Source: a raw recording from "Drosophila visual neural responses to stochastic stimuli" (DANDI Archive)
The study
The authors altered ion channel expression in single cell types of the fly's motion-detection circuit to ask how the timing of excitatory and inhibitory inputs sets the speed tuning of motion detection. Direction-selective T4 cells (light edges) receive excitation from Mi1 and Tm3 and inhibition from Mi4 and CT1.

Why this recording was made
It belongs to a set imaging Mi1 in control and manipulated flies during visual stimulation. Here a living female overexpresses the potassium channel slowpoke in Mi1 (Mi1_GC6f_slo). Two-photon imaging (930 nm) of the optic lobe; one grey panel shows GCaMP6f in Mi1, brighter as calcium rises. What was shown during the clip, and when, is not stored. The clip runs 0 to 59.69 s, 195 frames, each averaging 4 raw frames (about 0.31 s), which blurs faster changes. Times assume 13 Hz; the series header says 3 Hz, taken to be an error. Frames appear already motion-corrected, so black margins and jumps can occur; bleaching is uncorrected. Contrast is fixed; 1 px smoothing; enlarged 2x. Scale and orientation are unknown. Stripes or uniform background flicker are probably stray stimulus light.

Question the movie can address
Does Mi1 fluorescence change during the clip, and if so where, when and how uniformly across the labelled processes?

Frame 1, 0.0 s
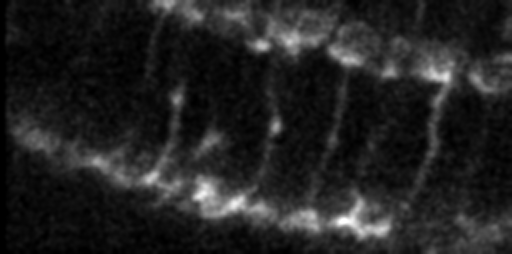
Mi1 neurons relay brightness increases through the fly's medulla, one per column, so neighbouring cells sample neighbouring points in visual space. In other work, L1 inhibits Mi1 (PMC6079023), and light weakens that glutamatergic input; yet Mi1's light response also uses GABA receptors and survives losing the glutamate-gated chloride channel in single cell types (PMC6845231), so L1 is not the whole story. Depolarised Mi1 takes up calcium, and its cholinergic output excites T4 dendrites in M10 alongside Tm3, while Mi4 and CT1 supply inhibition with different timing. Slowpoke is a calcium-activated potassium channel, so its overexpression could speed repolarisation and shorten Mi1's responses, shifting T4's speed tuning. This clip can show only Mi1 calcium, blurred over 0.31 s, with no stimulus record or control beside it.

Two bands of Mi1 arbors are joined by thin, roughly parallel neurites carrying occasional swellings, as expected of columnar cells spanning medulla layers. Neurites also seem to continue beyond the upper band, so the lower one is probably the M9/M10 output layer and the upper one M5, where Mi1 has dendrites as it does in M1 (PMC7655108), though orientation is unknown. Some neurites are visible only in part, probably because they leave the optical section.

GCaMP6f is brightest in several arbor clumps and weak in most connecting neurites. Arbor density, expression and focus could each produce that pattern, so this frame does not tell whether the cells are resting or responding; later frames must show which signals change.

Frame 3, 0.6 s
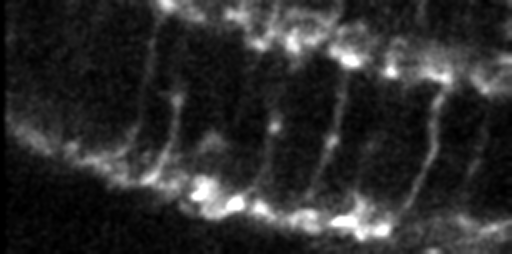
The optical section probably settled at a slightly different depth in the Mi1 columns during this interval, so a calcium rise cannot be read cleanly. GCaMP6f brightens in arbor clumps of both bands, mostly by 0.3 s and a little more by 0.6 s. Over the same time, one neurite becomes traceable from the upper band to the lower, and another appears faintly at the far end of the row. Meanwhile, the upper part of a middle neurite and an isolated patch above the lower band fade, and swellings look sharper. Gains and losses side by side fit tissue movement along the focus axis better than calcium alone.

A calcium rise may still contribute: Mi1 cells depolarised by light would be expected to brighten in several columns and in both arbor layers. If so, later frames should show the clumps rising or falling while neurite outlines stay the same. Slowpoke's effect cannot be judged here.

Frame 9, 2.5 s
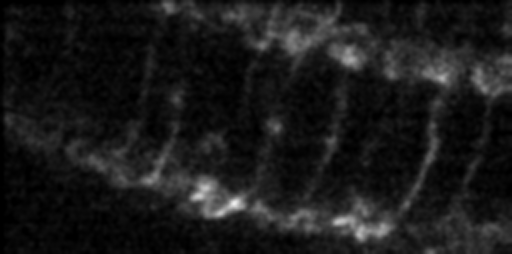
Mi1 calcium may have dropped across many columns at once at the end of this interval. From 0.6 to 2.2 s, the arbor clumps fluctuate without a sustained shared trend. Between 2.2 and 2.5 s, GCaMP6f dims in both arbor bands, in most connecting neurites and in their swellings, while many clumps keep their outlines.

A decrease in light across these columns could do this: in other work, darkening increases L1's glutamate release, which inhibits Mi1 and reduces its calcium entry. GCaMP6f can begin to decay within one averaged frame, although the stimulus is unknown.

Depth movement is still a serious alternative. As the rest dims, two neurite segments below the upper band become clearer, the outermost neurite becomes traceable up to that band, and the lower-band arbor near it loses its bright edge. Both processes may contribute. Recovery with the same neurites in view would favour calcium; slowpoke's role remains untestable without a control.

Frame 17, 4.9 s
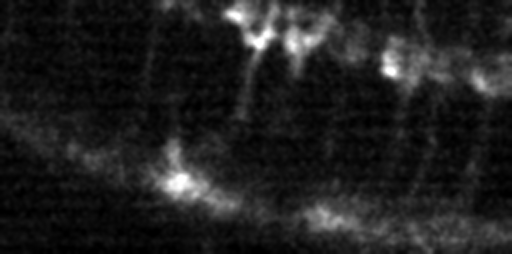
A subset of Mi1 columns probably underwent two brief calcium rises late in this interval, at 4.3 and 4.9 s. GCaMP6f partly recovers by 2.8 s, then falls broadly by 3.4 s. At 4.3 s the upper band brightens by about a quarter, mainly in the first fork and the fourth arbor, while the lower band hardly changes. Both bands then dim by about a third at 4.6 s. At 4.9 s the two forks and the fourth arbor double and the main lower clump nearly triples, while the third arbor gains only about a fifth and the last arbor about half. The upper arbors largely keep their forked outlines between the two rises, which favours calcium over a change of depth.

Selective brightening would fit light increasing over only part of visual space, relieving L1 inhibition in those columns. Calcium entering both arbor layers of the same cells is plausible, but no bright neurite visibly links them.

The section also drifted: from 2.8 to 4.6 s, the strongest neurite fades while another appears beside it. The new stump above the brightest lower clump could therefore reflect depth too, and so could part of the columns' apparent selectivity. The partial recovery at 2.8 s means the 2.5 s fall was not a single sustained drop.

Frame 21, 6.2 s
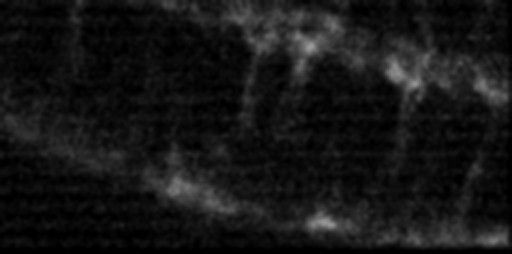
The calcium rise proposed at 4.9 s, if real, was brief, but the section moved as it ended. At 5.2 s the first fork, the fourth arbor and the main lower clump all lose a little under a third of their GCaMP6f, and by 6.2 s both the fork and the clump have fallen to about two fifths of their 4.9 s level. Upper and lower arbors falling by the same fraction could reflect calcium clearance after a short depolarisation, helped by renewed L1 inhibition. Added slowpoke current could hasten it, but there is no control to test that.

Depth, however, changed with it, more than in any earlier step. As the arbors dim at 5.2 s, neurites descending from the second and third arbor groups become clearer and longer, and another appears at the sparse end of the upper band. Selective activation of columns at 4.9 s is therefore hard to separate from these arbors passing through the section.

The same main neurites then blur at 5.5 s, sharpen and brighten at 5.8 s, and blur again at 6.2 s. Small tissue movements probably explain much of this alternation, though shared calcium fluctuations could add to it. The stump above the lower clump persists through 5.8 s, so it is probably a real neurite segment.

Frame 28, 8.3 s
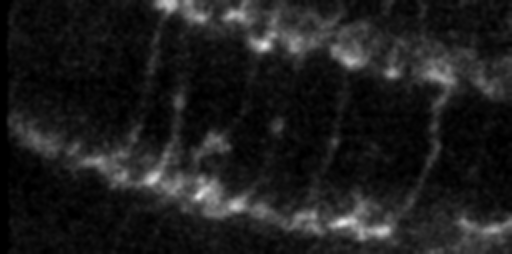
Mi1 calcium probably rose twice in this interval, but in two different sets of processes, because the tissue shifted in between. From 6.2 to 6.8 s, GCaMP6f climbs in upper-band arbors, their descending neurites and the main lower-band clumps, most strongly in one forked arbor. Sharper focus could explain the first step, but by 6.8 s that arbor and its neurite brighten further without becoming sharper, which favours calcium. Light relieving L1 inhibition could depolarise several columns in this way.

Between 6.8 and 7.4 s, the section moves to other parts of the columns: the bright neurites disappear, and thinner ones with swellings, plus an isolated patch, come into view. The new lower-band arbors are therefore not newly active cells. Signal is low in both bands at 7.7 s. The lower, probable output band then rises first, by about half at 8.0 s and a fifth more at 8.3 s, while most of the upper band's gain comes at 8.3 s. The main neurites and the patch remain, which suggests a shared Mi1 calcium increase, although some neurites also become more continuous, so focus may contribute to the difference between layers.

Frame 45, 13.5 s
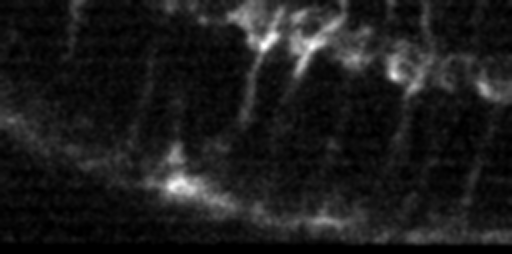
Mi1 cells in several columns probably shared repeated brief calcium rises from 8.9 to 11.1 s, the clearest sequence so far because the section nearly held its depth. After dipping at 8.6 s, GCaMP6f jumps at 8.9 s by about half in the lower band and two thirds in the upper, then drops below its 8.3 s level by 9.5 s. Another rise follows at 9.8 s. From 10.5 s arbors in both bands brighten by a quarter to a third and stay bright at 11.1 s, with the same neurites, swellings and isolated patch in view. At 11.4 s both bands lose about a third of their signal while those outlines remain, so calcium clearance is a better explanation for this fall than movement. Light relieving L1 inhibition and inhibition then returning across these columns could do this, though neurites at the far end sharpen at 8.9 s and focus may add there.

The tissue then moved: at 11.7 s these processes blur, and the lower band's surge at 12.0 s arrives with other columns' neurites, so it is largely new sampling. By 13.2 s the forked upper arbors and the stump above the main lower clump are back near the earlier depth and bright. Some were already faintly visible at 12.6 s, so calcium may contribute, but sharpening outlines leave focus as a serious alternative. The lower band has already eased by 13.5 s.

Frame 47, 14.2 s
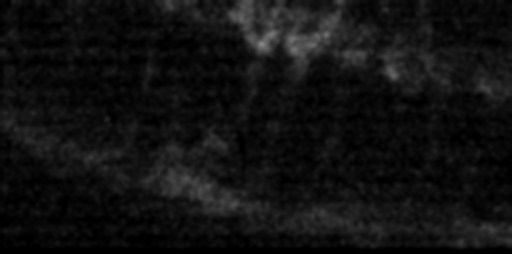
Mi1 calcium probably fell further across several columns just after 13.5 s, before a change of depth obscured the rest. By 13.8 s GCaMP6f has dimmed by nearly a third in both bands, while the first two upper arbors, the neurite descending from the first, and the main lower clump with its stump keep their outlines. Renewed L1 inhibition as light decreases could stop calcium entry, and GCaMP6f can decay this quickly. Slowpoke current might help repolarise the cells, but this clip cannot test that.

Focus may already contribute at 13.8 s, since the neurite below a farther upper arbor almost disappears. By 14.2 s it probably dominates: the upper forks lose their sharp branches, the descending neurites nearly vanish and the lower clump becomes diffuse, yet the small patch beside the stump remains about as visible as before. The loss is therefore uneven, and its full size and speed cannot be taken as calcium clearance.

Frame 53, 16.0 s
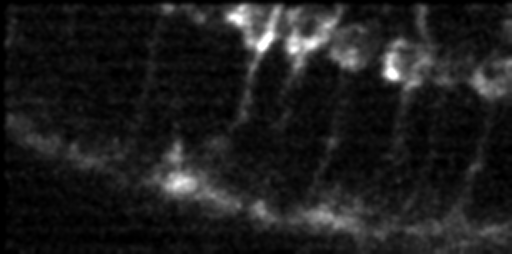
Mi1 calcium was probably low at 14.5 s and then rose in two steps across several columns. By 14.5 s the upper forks and the tops of their descending neurites are defined again, yet GCaMP6f stays dim, which supports a real calcium fall within the earlier loss. By 14.8 s arbors in both bands brighten sharply. Light relieving L1 inhibition could depolarise these cells together, but depth changed too: the neurites below the first two arbors fade as the one below the third, with its swelling, becomes clear.

After a partial dip at 15.1 s, the second rise runs to 16.0 s. From 15.7 to 16.0 s the third arbor brightens while its neurite and swelling hardly change, so calcium may have risen mainly in the arbor, where synapses are concentrated. Neurites below the fourth and last arbors become clearer, however, so sharper focus probably inflates the rise. The hollow upper arbors probably surround other neurons' unlabelled processes in each column.

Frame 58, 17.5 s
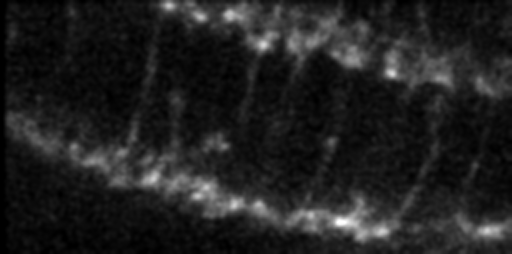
Mi1 calcium probably fell across several columns just after 16.0 s, but the tissue then moved, so most of the later redistribution is not activity. At 16.3 s GCaMP6f dims in both bands while the first two upper arbors keep their forks. A neurite from a farther column briefly appears, so depth contributes. By 16.6 s that neurite is lost again and the forks brighten, yet the main lower clump and third arbor stay dimmer than at 16.0 s, consistent with lower calcium after light relief of L1 inhibition ended.

From 16.9 to 17.2 s, the section passes into other parts of the columns: the forks fade as the isolated patch and neurites seen around 8 to 11 s return. The fuller lower band is therefore mainly newly sampled arbors. Between 17.2 and 17.5 s, lower-band arbors and the third upper arbor brighten while the patch does not, so a calcium rise is possible, though sharper swellings and neurites implicate focus too.

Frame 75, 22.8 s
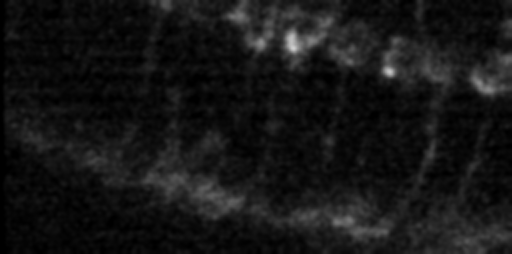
Mi1 cells in several columns probably shared a calcium rise by 19.4 s and two short ones at 20.9 and 21.5 s, then lost calcium quickly at 22.2 s. After dimming slightly at 18.5 s, arbors in both bands brighten by 19.4 s with many of the same neurites in view, although crisper swellings allow a focus contribution. By 20.3 s the section has shifted, bringing in a neurite at the sparse end and another between the fourth and last upper arbors.

From 20.6 to 20.9 s GCaMP6f climbs in one step, most strongly in the third and fourth arbors, then loses about a third in both bands at 21.2 s and regains it at 21.5 s. Light flickering across these columns could do this by repeatedly relieving L1 inhibition, but neurites shift in clarity and the isolated patch fades up to 20.9 s, so depth probably contributes.

Between 21.8 and 22.2 s both bands dim by about a third while the long curved neurite keeps its brightness and form, so calcium probably fell in the arbors. By 22.8 s the lower band is diffuse and the third arbor has lost its bright core, yet the second arbor shows a sharp bright edge. That uneven further loss suggests a tilt or depth change, and cannot reveal slowpoke's effect.

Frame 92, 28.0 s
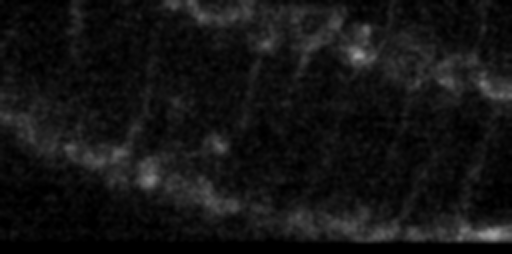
Mi1 calcium probably rose in some columns between 23.7 and 24.9 s, then fell and recovered sharply, though the tissue also returned to the depth seen near 13.5 s. At 23.7 s the second upper arbor and the top of its neurite are already outlined but dim, so the later GCaMP6f increase there favours calcium entry, perhaps as light relieves L1 inhibition. The first arbor's neurite and the stump at the main lower clump emerge only with the brightening, so focus contributes.

The forks peak at 24.9 s, lose roughly half of their signal by 25.5 s and regain most of it at 25.8 s. The fourth arbor and main lower clump dip and recover with them, and the forks, stump and descending neurite stay in view. A short shared calcium fall fits this better than a change of depth. The forks repeatedly dominate at this depth, so good focus or strong expression may explain their prominence better than selective activation of their columns.

By 27.1 s the section has moved to other parts of the columns, so the forks' loss is not calcium clearance. By 28.0 s several neurites and the third arbor dim while the isolated patch persists; lower calcium is possible, but a newly distinct lower-band spot implies further movement.

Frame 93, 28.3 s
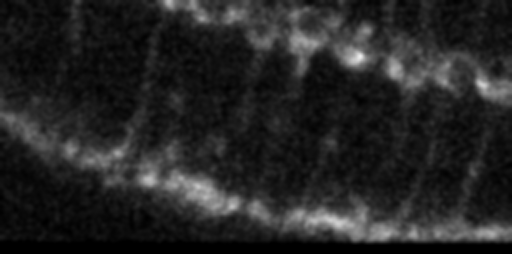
Mi1 calcium probably rose across many columns in this single step, but the section also changed depth, so the size of the response cannot be read. GCaMP6f roughly doubles along the lower band and in the upper-band arbors, far beyond the usual frame-to-frame flicker. A shared light increase relieving L1 inhibition could open calcium entry in both layers this quickly, and gains concentrated in the arbors fit calcium entering near synapses.

The depth change shows in the opposite behaviour of nearby processes. The isolated patch and the neurite above it fade, while a different neurite with a swelling emerges farther along the row and other columns' neurites become clearer. Upper arbors also regain hollow outlines, so sharper focus or newly sampled arbors probably supply part of the gain. The distinct lower-band spot from 28.0 s gains about 60 per cent while its neighbours nearly triple. The increase is therefore not uniform, though that need not mean this spot's column was less active.

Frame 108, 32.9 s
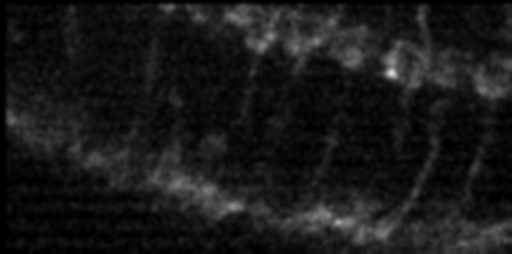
Mi1 calcium probably rose in many columns at 30.8 s, stayed high to 32.0 s, then fell by 32.9 s. From 29.8 to 31.4 s the section nearly holds its depth, with the isolated patch and the long curved neurite in view. GCaMP6f dips at 30.2 s, then climbs by about a third to a half in both bands by 30.8 s. Light relieving L1 inhibition could depolarise these cells, with calcium entering mainly near their synapses. The level then holds in the lower, probable output band and edges up by about a tenth to a peak at 32.0 s. The upper band gains more in that last step, but neurites there become clearer and the patch dims, so a small depth change probably adds to it.

By 32.9 s the lower band has lost more than half of its GCaMP6f, and the patch and most upper arbors are low too. The curved neurite persists, so some loss is probably calcium clearance as inhibition returns. However, one hollow upper arbor and the neurite above it sharpen, so depth changed again and neither the size nor the speed of the fall can be attributed to slowpoke.

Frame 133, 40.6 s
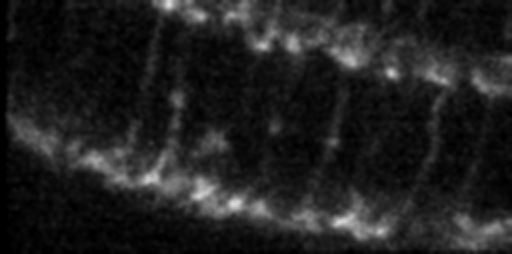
Mi1 calcium probably rose across many columns at 36.9 s, although one lower arbor is the brightest. The section first moved between 32.9 and 34.2 s, bringing back the forked upper arbors, so their appearance is not activation. Signal is low at 35.1 s and dips again by 36.3 s. At 36.6 s GCaMP6f climbs in the main lower clump and the first fork while another lower clump barely changes. By 36.9 s the rise is general: the lower band has gained about 85 per cent and the upper about 75 since 36.3 s, and the third upper arbor and the other lower clump nearly double. The main clump's prominence therefore reflects its high starting brightness and the first step more than a response confined to one column. Light relieving L1 inhibition could drive this, but a neurite at the sparse end appears, so depth contributes.

By 38.2 s larger tissue movement removes the forks and stump, so their loss does not measure calcium clearance. At 38.8 s, as different processes come into view, both bands roughly double from 38.5 s, then dim again by 39.4 s, a brief rise that may include calcium. By 40.6 s arbors brighten again in both bands while the isolated patch changes little. A shared calcium rise is possible, but newly clear neurites and swellings show that focus or depth changed too, leaving slowpoke's effect unresolved.

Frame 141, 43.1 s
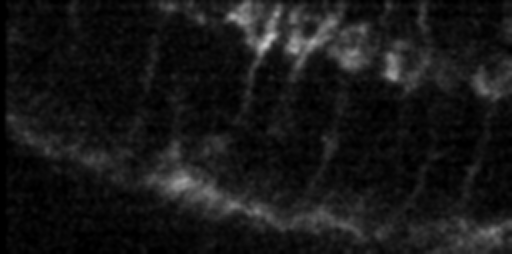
Mi1 calcium probably rose across several columns at 41.8 s, before the tissue moved to another depth. After GCaMP6f dims by 41.5 s, mainly in upper-band arbors, it increases at 41.8 s in lower-band clumps that largely keep their outlines, in several upper arbors and in connecting neurites. Light relieving L1 inhibition could depolarise these cells together, but the neurites also become more continuous and the isolated patch does not brighten, so focus contributes.

At 42.2 s the section catches an intermediate depth: the curved neurite persists as those below the first two upper arbors emerge and the patch nearly fades. The third arbor, its neurite and its swelling brighten together, which could be activity or better alignment with the section.

By 42.8 s the forks and stump dominate, so the lower band's collapse is not simply calcium clearance. The main lower clump then dims and blurs by 43.1 s while the forks stay bright, suggesting continued tilt or drift, perhaps with some local calcium loss.

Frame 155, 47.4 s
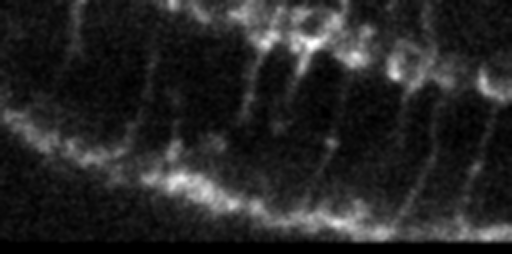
Mi1 calcium probably rose briefly at 44.0 s and then across many columns at the end of this interval, although the section also moved. From 43.1 to 43.7 s GCaMP6f changes little overall, the first fork dimming as the second brightens. At 44.0 s both bands gain about a third to a half, clearest in the forks, fourth arbor and main lower clump, which keep their outlines; the gain is gone by 44.6 s. Such a short shared pulse could follow a brief light increase relieving L1 inhibition.

By 45.2 s the tissue has shifted: the first fork and the third arbor's neurite fade, and the fourth arbor's neurite appears. The lower band breaks into separate clumps, probably the output arbors of single columns caught at this depth. The second and fourth neurites then sharpen by 45.8 s, which is mainly focus.

From 46.8 to 47.4 s GCaMP6f nearly doubles along the lower band. The returning swelling and other neurites show that newly sampled arbors contribute, but the band far outshines its level at 43.1 s, when many of the same processes were visible. That favours added calcium, perhaps after light relieved L1 inhibition. A slightly lighter background suggests stray light may add a little.

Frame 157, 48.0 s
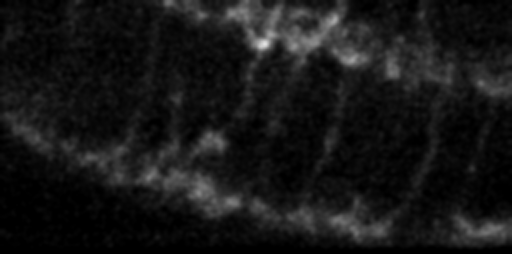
Mi1 calcium probably stayed high in many columns through 47.7 s, then fell by 48.0 s as the tissue also moved. At 47.7 s GCaMP6f remains strong in the main lower-band arbors and the upper forks even though the background has darkened, so stray light explains little of the earlier surge. The lower band already dims toward its sparse end, but neighbouring neurites there shift in clarity too.

By 48.0 s the lower, probable output arbors lose much of their signal, yet several keep their clumped arrangement. Renewed L1 inhibition could halt calcium entry and allow this decay. Depth must contribute, however: the isolated patch brightens, the third arbor's neurite becomes more continuous, and the second arbor's bright stalk fades as its hollow outline opens. The first arbor keeps a bright tip. This uneven loss means the speed of the fall cannot be read as calcium clearance or credited to slowpoke.

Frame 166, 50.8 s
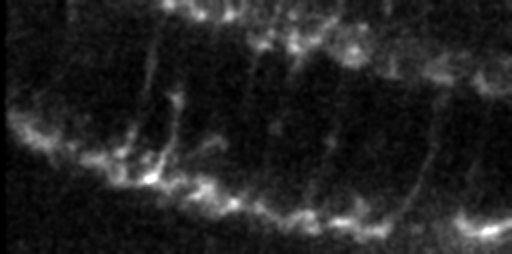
Mi1 calcium probably rose across many columns at the end of this interval, after several seconds of tissue drift. From 48.0 to 48.9 s the neurite carrying a swelling and a bright foot in the lower band becomes clear again, as it was around 41 s. Its foot lies beside the main lower clump, not over it, so it is a separate branch from the stump seen at other depths. The third upper arbor's neurite fades meanwhile, so this is movement into a different depth. Many other lower arbors are dim at 49.2 s, which fits low calcium but could also reflect that shift.

The lower band recovers gradually to 50.2 s, brightens at 50.5 s and again at 50.8 s, when GCaMP6f also jumps by about a third in the upper arbors. The swelling, neurite and foot keep their form. Light relieving L1 inhibition could depolarise these Mi1 cells together. The isolated patch fades as clumps sharpen, so focus probably inflates the rise. The foot had already brightened by 49.8 s, when its neighbours gained less, showing that columns do not change uniformly.

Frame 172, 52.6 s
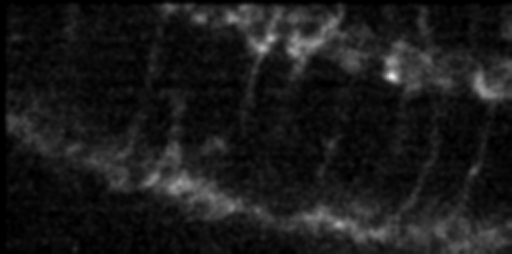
Mi1 calcium probably climbed a little further in many columns to 51.4 s, then fell from 52.0 to 52.6 s as the tissue moved. GCaMP6f in the lower, probable output band is about a sixth above its 50.8 s level at 51.4 s and still strong at 51.7 s, which suggests depolarisation outlasting a single frame, perhaps with sustained relief of L1 inhibition. Meanwhile the upper forks and several neurites become clearer, so the section was already drifting.

Between 52.0 and 52.3 s, the bright foot and neighbouring lower clumps lose a quarter or more of their signal while keeping their positions and rough form, yet the upper forks hardly dim. Calcium clearance as inhibition returns should affect both layers, so this difference points to depth or tilt as well. By 52.6 s the clumps are diffuse while the first fork's neurite, the hollow last arbor and its beaded neurite remain distinct, leaving slowpoke's effect unresolved. As the foot dims, a second branch beside it becomes clear, joining the same neurite above the main lower clump. This branch is probably the stump seen at other depths, so foot and stump may be two branches of one Mi1 axon.

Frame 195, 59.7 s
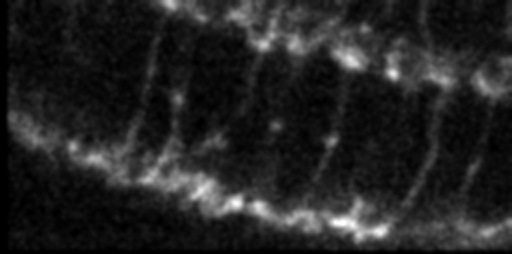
Mi1 calcium probably rose and fell several times as the tissue shifted between depths, ending with a broad rise at 59.7 s. GCaMP6f dips at 53.2 s, recovers by 54.2 s in forks, fourth arbor and main lower clump, and drops again at 54.5 s. By 55.1 s the section has moved, exposing other neurites and isolating a lower-band clump. From 55.1 to 56.0 s both bands lose about a third while this clump, the second fork and its neurite keep their positions and rough form; at 56.6 s they are nearly twice as bright as at 56.0 s. Calcium falling under renewed L1 inhibition and then rising fits this, though blurring suggests focus contributes.

By 58.5 s the isolated patch, swellings and other columns' neurites have come into view, so the recovery after a low at 57.2 s is partly new sampling. After a short dip at 59.1 s, lower-band and several upper arbors brighten strongly to 59.7 s with many of these processes still in view. Light relieving L1 inhibition could drive this shared calcium entry, but the patch dims and neurites sharpen, so depth still contributes.

The strong final signal argues against bleaching having dominated. Mi1 fluorescence clearly changes, often across columns but unevenly; neither its stimulus dependence nor slowpoke's effect can be established here.

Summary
Mi1 neurons carry brightness increases through the medulla, one per column. In other work, light reduces inhibition of Mi1 from L1 and through GABA receptors (PMC6845231), calcium enters, and Mi1 excites T4 in M10. Here, columnar neurites join two arbor bands, the lower probably being M9/M10. Mi1 calcium probably rose and fell repeatedly across many columns. The signal is strongest in the first two seconds, then drops by about 43 per cent in both bands at 2.5 s. Later broad rises come near 8.9, 10.8, 16.0, 20.9, 28.3, 30.8, 36.9, 47.4, 50.8 and 59.7 s. Several last only one or two averaged frames. Falls at 2.5, 11.4 and 16.3 s, with the same processes in view, fit calcium clearing as inhibition returns, but stimulus timing is unknown.

The tissue also moved through depth in a slow, nearly regular cycle of about 10 s. Forked upper arbors and a stump over the main lower clump return around 5, 15, 25, 35, 45 and 55 s. Between those times the section catches an isolated patch and different neurites, and the lower band looks brighter. Many appearances and losses are therefore sampling rather than activity.

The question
The movie answers this partly. Mi1 fluorescence clearly changes, in both arbor bands, often within one or two averaged frames. In the steps where the view changes least, the two bands rise and fall together and the connecting neurites change less, so the fast changes are shared across columns and centred on arbors. Their sizes differ between columns. The best evidence for calcium is the fall at 2.5 s, the rise to 10.8–11.1 s and loss of about a third at 11.4 s, and the rise at 30.8 s. A comparison of similar views at different depths suggests that depth alone could account for more than half of the lower band's variation. In one control fly with a steadier view, brightness changed by about 4 per cent per frame, against about 16 here, so movement may inflate these changes, though the stimuli may have differed. At matched views there is no consistent bleaching. Amplitudes, decay speeds and column-by-column differences are not reliable. Stimulus dependence and slowpoke's effect cannot be determined without stimulus times and matched controls.

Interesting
1. Several upper arbors look hollow, especially at 16.0, 45.8 and 47.4 s. Mi1 branches probably wrap around other neurons' processes in each column. I am fairly confident of the hollow form, less of its cause. Co-labelling L1 or other columnar neurons, or matching to electron microscopy, would test it.

2. Swellings recur on the same neurites between the bands, as at 0.0 and 59.7 s, and one such neurite divides into two branches just above the lower band, seen most clearly near 51–52 s. Swellings could hold mitochondria or synapses, or be sites of calcium entry; their presence is fairly certain, their function is a guess. Mitochondrial and presynaptic markers, with faster calcium imaging, would separate these.

3. The depth cycle repeats about every 10 s, whereas the fast brightness changes left after comparing similar views have no clear rhythm and last a frame or two. The cycle may come from the fly's body movements or from the preparation; a second slowpoke fly shifted with a similar period for part of its recording. The irregular changes could follow a flickering stimulus or residual movement. Confidence is high for the cycle, low for its cause. Volumetric imaging with a calcium-insensitive marker, stimulus timestamps and behaviour video, including trials in darkness, would test this.

